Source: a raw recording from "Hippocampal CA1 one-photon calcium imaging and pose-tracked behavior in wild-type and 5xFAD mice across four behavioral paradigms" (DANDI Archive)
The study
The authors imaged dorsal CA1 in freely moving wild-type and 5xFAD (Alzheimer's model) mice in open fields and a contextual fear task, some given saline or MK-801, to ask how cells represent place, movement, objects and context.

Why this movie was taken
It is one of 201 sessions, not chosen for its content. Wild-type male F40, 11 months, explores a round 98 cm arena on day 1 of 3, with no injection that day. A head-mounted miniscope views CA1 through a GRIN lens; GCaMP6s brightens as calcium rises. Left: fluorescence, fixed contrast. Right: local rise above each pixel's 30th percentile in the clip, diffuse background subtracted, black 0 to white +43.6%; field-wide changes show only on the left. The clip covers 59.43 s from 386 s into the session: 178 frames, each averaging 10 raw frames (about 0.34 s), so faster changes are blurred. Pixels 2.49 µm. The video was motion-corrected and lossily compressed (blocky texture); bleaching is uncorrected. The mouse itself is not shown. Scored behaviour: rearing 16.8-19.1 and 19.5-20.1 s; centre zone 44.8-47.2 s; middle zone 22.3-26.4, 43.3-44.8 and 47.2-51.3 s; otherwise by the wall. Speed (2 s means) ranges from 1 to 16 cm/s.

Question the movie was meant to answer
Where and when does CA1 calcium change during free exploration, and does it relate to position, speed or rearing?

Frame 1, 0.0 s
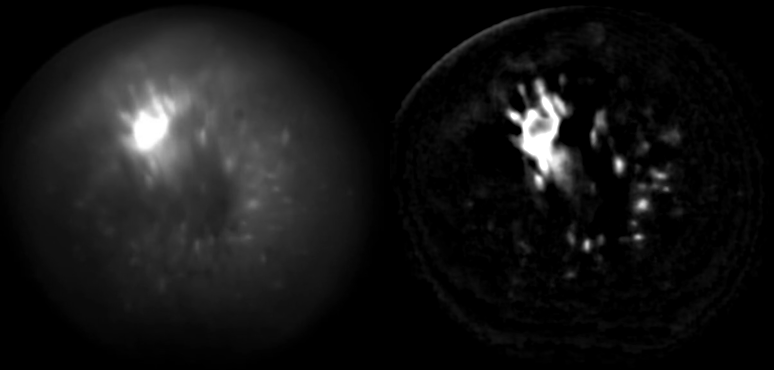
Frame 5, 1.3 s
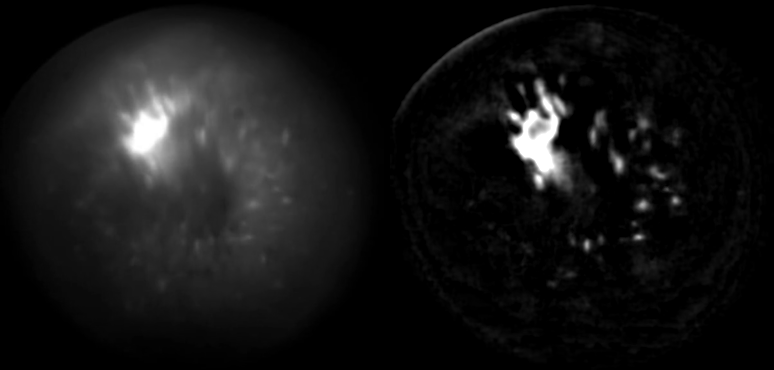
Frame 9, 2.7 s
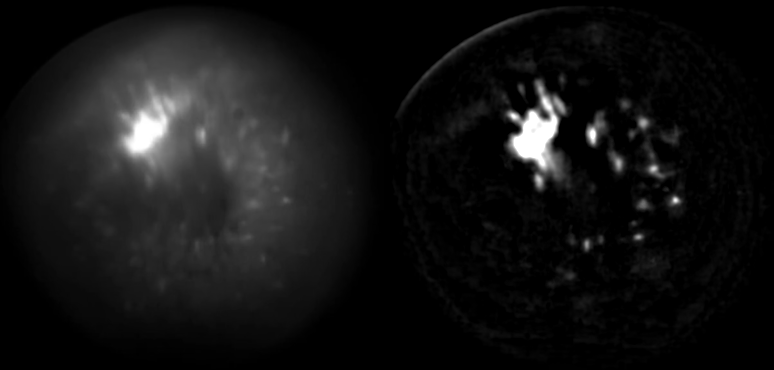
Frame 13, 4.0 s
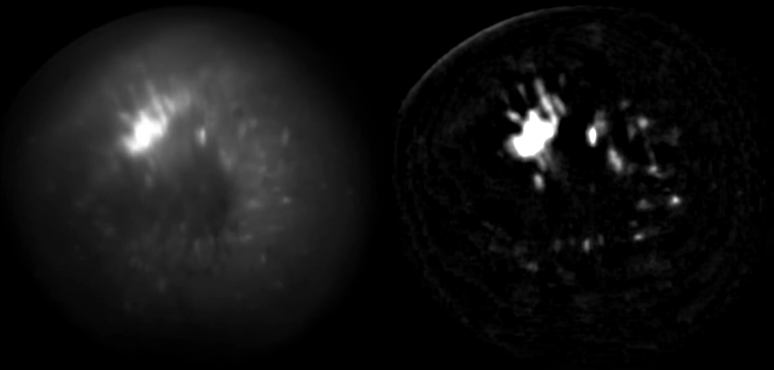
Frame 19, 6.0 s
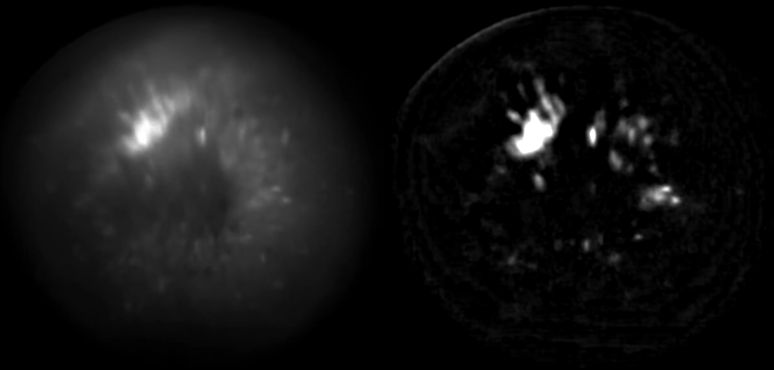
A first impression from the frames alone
A patch of CA1 a few hundred micrometres wide starts saturated and loses its calcium signal over about 25 s, with its parts peaking and fading at different times. Seen: the patch dominates at 0.0 s with its core pinned at the top of the recorded range. The lower flank peaks near 1.3 s and the outer lower edge near 2.0 s. The hazy flank is gone within a few seconds, while the core separates into pieces by 11.8-16.8 s and is nearly gone in the relative view by about 26 s. Established: GCaMP6s decays within seconds after one burst, so a 25 s decline needs sustained calcium entry, a slow non-spike source, or abnormal handling. Inference: the sequential peaks and size resemble the tail of a local calcium wave (an indicator-related microwave in neurons, or glia if they express the indicator). Prolonged firing by clustered cells is the ordinary alternative. The onset precedes the clip, so its trigger and direction of spread are unknown.

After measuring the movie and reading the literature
Fading calcium flare in one hippocampal patch
In one of six clips, a brightly labelled patch of a healthy mouse's hippocampus is already glowing beyond the camera's range at the start, keeps brightening on one side for up to two seconds while the other fades, and is gone in 15-20 seconds; whether this is a known side effect of the calcium sensor or very strong firing by crowded cells cannot be settled without the missing onset.

The decisive test cannot be run: the onset lies before the clip, so no expanding front can be seen. What follows is one event in one of six clips.

At the start, a densely labelled part of CA1 is clipped at the camera limit (589-615 pixels). The strong part is about 125-185 µm wide and the halo about 250 µm, some of it scattered light. Around it, 50-75 µm from the centre where nothing is clipped, fluorescence is up 67%. The largest rise of the same patch in F40's fear session gives 5.5%, and two sites in another mouse about 5%. The core rises at least 171 units; the largest of 44 other spots in this clip rises 71. It does not recur in the sampled frames of the rest of the clip.

The sequence is real. The upper right fades from the first frame while the lower left brightens for 1.3-2.0 s, as one contiguous zone, and the contour moves 13-19 µm that way in 2 s. Averaging to 0.34 s, compression and the authors' motion correction could not create a lopsided 2 s change with structures elsewhere still to 0.2 px. But clipping hides the centre, one-photon scatter merges sources, and the excerpt removes the onset, so a late second fixed focus can look like spread. A simulation confirmed that component counting cannot separate the two. One shared time course carries 95.5% of the signal, and plane fits give no clear front, with nominal speeds above published microwaves.

One leg of the first reader's argument fails. The patch is down to 21% at 10 s and about zero at 20 s, and its median half-fall of 4.25 s lies within the range of 28 ordinary cells (medians 3.4-4.0 s by two methods). Slow decay belongs to the preparation, not to this event.

Strength, confinement and the small shift resemble the nearest paper opened, PMC11265795: microwaves of 200-300 µm and 5-25 µm/s after high-titre AAV indicator delivery. This mouse received AAV-DJ-CAG-GCaMP6s at about 1x10^13 vg/ml. I give that reading about 45%, against 38% for very strong normal co-activity of crowded cells. Glia (8%) are possible because CAG is not neuron-specific. A seizure wave is unlikely, since kainate waves fill the imaging field, and optics are unlikely, although the whole field does dim by 20 s.

Cause and cell type are untested. The record mentions no such event and no paper on the dataset was found. The next step is to view the raw session before 386 s for the onset and to search F40's sessions for repeats.

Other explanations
1. Very strong but otherwise ordinary co-activity of crowded, bright, overlapping cells, merged by one-photon scatter; about 38%. For: the same patch is bright at baseline and makes a weaker cluster rise in F40's fear session; pieces fade separately; decay falls inside the range of 28 ordinary cells; two fixed foci could explain the shift. Against: strength, extent and 1-in-6 rarity.
2. Astrocyte or mixed glial event (CAG is not neuron-specific: established knowledge); about 8%. For: haze and multi-second timing. Against: decay like neuron-like spots. The radial 'branches' are not evidence for glia, since cells elsewhere are also stretched toward the field centre (by eye).
3. Local epileptiform or spreading-depolarisation event; about 5%. Against: kainate waves spread over the whole imaging field; the remote field is nearly flat while the patch halves; speed stays 4-9 cm/s in the first 10 s (metadata).
4. Optical, focus, illumination or static source; about 4%. Against: shift <=0.2 px and local loss. Partly for: sharpness falls 12% in 7 s, and the whole field dims by 20 s, but neither is local or timed with the flare.

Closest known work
Nearest: PMC11265795 (opened, passages and one long section), aberrant CA1 calcium microwaves after AAV indicator expression, 200-300 µm, 5-25 µm/s, plateau-like, dependent on titre and expression time. Same: region, size, confinement, GCaMP6s, similar titre. Differs: two-photon, mainly synapsin promoter and AAV1/9, full tracked travel; here one-photon, freely moving, AAV-DJ-CAG, one event and only its tail. Left as new: possible occurrence with this vector and method, not demonstrated.
PMC4770289 (opened, passages): kainate-evoked CA1 waves seen by microendoscope in freely moving mice; drug-induced and field-wide.
PMC8775446 (opened, passages): same vector type in CA1; no waves in the passages read.
PMC5604087 (abstract only): interictal-like events in GCaMP6 transgenic cortex; different tissue and delivery.

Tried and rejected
- Slow decay as a sign of abnormal handling: rejected. Patch median half-fall 4.25 s; 28 ordinary cells in this clip have medians of 4.0 s (background-subtracted) and 3.4 s (raw, quartiles 2.35-5.71 s).
- Single sweeping front: not found; half-fall and saturation-exit planes fit poorly (r2 0.17, 0.13; nominal 54 and 31 µm/s), peak-time plane r2 0.46 at a nominal 82 µm/s, faster than published microwaves.
- Moving against two fixed foci by component count: does not discriminate.
- One shared time course explains 95.5% of the unsaturated signal; the second adds 3.3%.
- Comparing >80% areas between clips was unfair near bright bases (up to 26% of inner pixels cannot reach +80% in one clip), so the halo test replaced it. The 48 and 28 µm maxima in F40's fear clip lie outside the patch; my earlier reading of them as the patch was wrong.
- F07 and F48 large regions: rim and edge brightening.
- High-pass traces inside the core peak at 6.7 s, distorted by saturation; not used.
- Behavioural trigger: onset missing, not testable.

